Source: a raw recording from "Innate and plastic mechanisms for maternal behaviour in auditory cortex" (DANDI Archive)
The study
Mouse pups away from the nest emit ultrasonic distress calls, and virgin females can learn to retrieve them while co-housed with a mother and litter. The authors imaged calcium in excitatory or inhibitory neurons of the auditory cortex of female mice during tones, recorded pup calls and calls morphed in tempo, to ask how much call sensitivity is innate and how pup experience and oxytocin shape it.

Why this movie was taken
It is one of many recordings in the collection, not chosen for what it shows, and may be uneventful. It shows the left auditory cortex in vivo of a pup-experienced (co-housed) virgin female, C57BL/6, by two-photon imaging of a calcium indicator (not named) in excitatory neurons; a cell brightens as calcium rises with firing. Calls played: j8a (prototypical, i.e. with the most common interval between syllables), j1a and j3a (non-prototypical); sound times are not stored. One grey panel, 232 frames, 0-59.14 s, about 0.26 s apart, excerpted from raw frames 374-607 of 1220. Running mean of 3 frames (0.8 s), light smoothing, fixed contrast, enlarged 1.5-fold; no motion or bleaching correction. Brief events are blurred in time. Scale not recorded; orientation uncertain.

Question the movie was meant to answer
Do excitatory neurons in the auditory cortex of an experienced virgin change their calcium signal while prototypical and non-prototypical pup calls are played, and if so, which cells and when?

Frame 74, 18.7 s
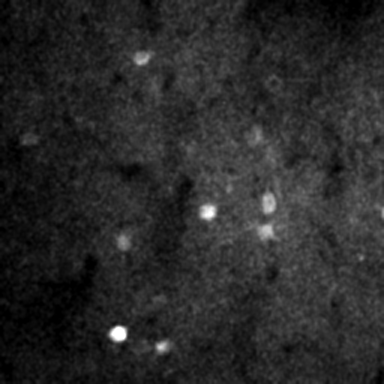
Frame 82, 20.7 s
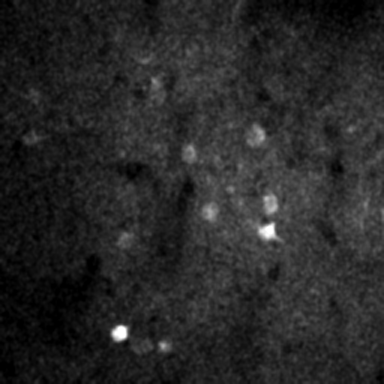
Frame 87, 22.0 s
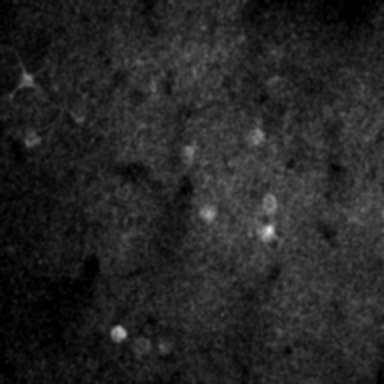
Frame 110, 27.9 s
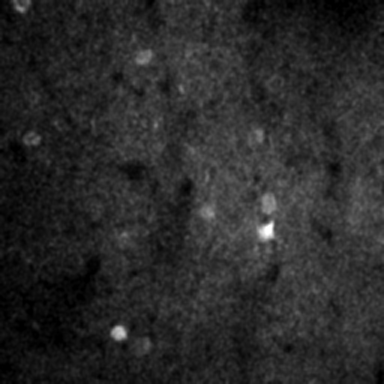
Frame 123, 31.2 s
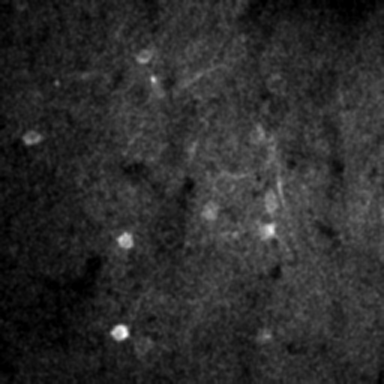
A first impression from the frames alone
The central neuron and a distant edge soma co-burst twice, skipping the angular neuron between them. Seen: the edge soma lights when the central neuron enters its burst near 16.9 s and is still visible near 18.4-18.7 s. It jumps again within a quarter-second of the central neuron at 32.5 s. After its early peak it falls but stays lit through the central plateau and is still faintly present near 40.5 s. The angular neuron between them fades or stays moderate both times. The notes linked the pair only at 32.5 s. The edge soma is not evident at the central neuron's shorter 13.0 s burst, so the coupling may be limited to heavy bursts. Inference: the two cells share an input, possibly the same call or a recurrent connection. A shift bringing both into view would not explain the central cell, which was already in focus.

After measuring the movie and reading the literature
The "edge cell" is probably a scanner ghost
The spot at the right margin that seems to fire with the central neuron is probably a copy of that same neuron in the last pixels of its scan lines, since 8 of 24 right-margin signals across recordings from four mice best match a distant structure on their own rows, against 1 of 20 at the left margin.

Two tests could not be run, so they come first. The raw 1220 frames and scanner settings were unavailable, so the cause of the edge signal is unproven. The source paper could not be opened.

The reader saw a second cell at the right margin firing with the central neuron. The light is real. It rises with the central neuron in both large events (r = 0.82), while the angular neuron between them does not follow. At the small 13 s burst it also rises, to 31 from about 6.5. Its apparent decline during the central plateau is uninformative because the central soma is clipped on display; the unclipped process beneath it peaks and falls with the edge.

The spot does not behave like a soma cut by the margin. As tissue moves sideways, a cut soma should show more or less of itself. Five real somata cut by virtual borders did so in 15 of 15 tests; the edge spot changed weakly in the opposite direction.

Other recordings point to an artefact. Among the strongest right-margin signals in six movies from four mice, 8 of 24 best match a structure on their own rows, often more than 100 pixels away, against 1 of 20 at the left margin and 4.4% by chance. In EV52 the match is r = 0.97 with an unclipped cell. In another EV42 session the central neuron's edge copy recurs, with r about 0.8.

Several results weaken this. Sixteen of 24 right-margin signals have no such match, including all six in one EV42 movie. In the main movie, the same-row match barely exceeds the best match elsewhere (0.88 against 0.87). Other bright cells in the main movie leave no visible copy. No single source column was found. The EV35 case is weaker (0.59 to 0.75), and when the centre is dim the main pair correlates only at 0.41.

My reading, about 93% likely, is a copy of the central neuron written into the ends of its scan lines, perhaps while the beam flies back. That cause is inference.

The preparation of the clip matters in part. The three-frame mean blurs timing, so near-simultaneous onset proves little, and contrast clipping made the two traces seem to diverge. By inference, smoothing of about one pixel and 1.5-fold enlargement could not copy a cell over 100 pixels. The 59 s excerpt offers only two large central bursts.

There is therefore no evidence here for shared input, recurrent connection or a common call response; call times are not stored. The last columns should be trimmed before cells are correlated.

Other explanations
Real second soma sharing input (about 5%): for, ordinary co-activity exists here (central with a lower-left cell r 0.73), and most bright cells leave no copy; against, the motion test and same-row copies in other mice.
Lateral shift bringing a cell into view (<1%): edge-shift r -0.12, and in the larger event tissue lay away from view.
Constant-offset echo (<1%): source x varies between recordings.
Saturation spill (<1%): EV52 and EV35 sources are 0-1% clipped yet copied; other clipped cells in the main movie give none.
Neuropil (<1%): survives surround subtraction.

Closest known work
PMC8387235 is the nearest paper opened (passages only): auditory cortex of co-housed virgin mice, but the passages read use fibre photometry and report no scan artefact. PMC9519743 (not opened; abstract opening only): misalignment in bidirectional raster scanning, the same broad class of fault but a different one. PMC6901683 (not opened; abstract opening only): two-photon population activity in auditory cortex, relevant only if the pair were real. PMC7677212: could not be opened. Left as new: nothing biological, only a caution about the right-hand columns of these files.

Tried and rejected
Lateral shift. Constant-offset copy. One fixed source column: null, with positive control recovered. Resemblance of the last column to columns 200-215 in mean images: unconvincing. Copies of 14 other ROIs in the main movie: none. Wider edge region in same-mouse movies: weak, r 0.37 and 0.11. Structures cut by the top edge as a motion control: too weak to use, r 0.28 and 0.29, so virtual borders were used.

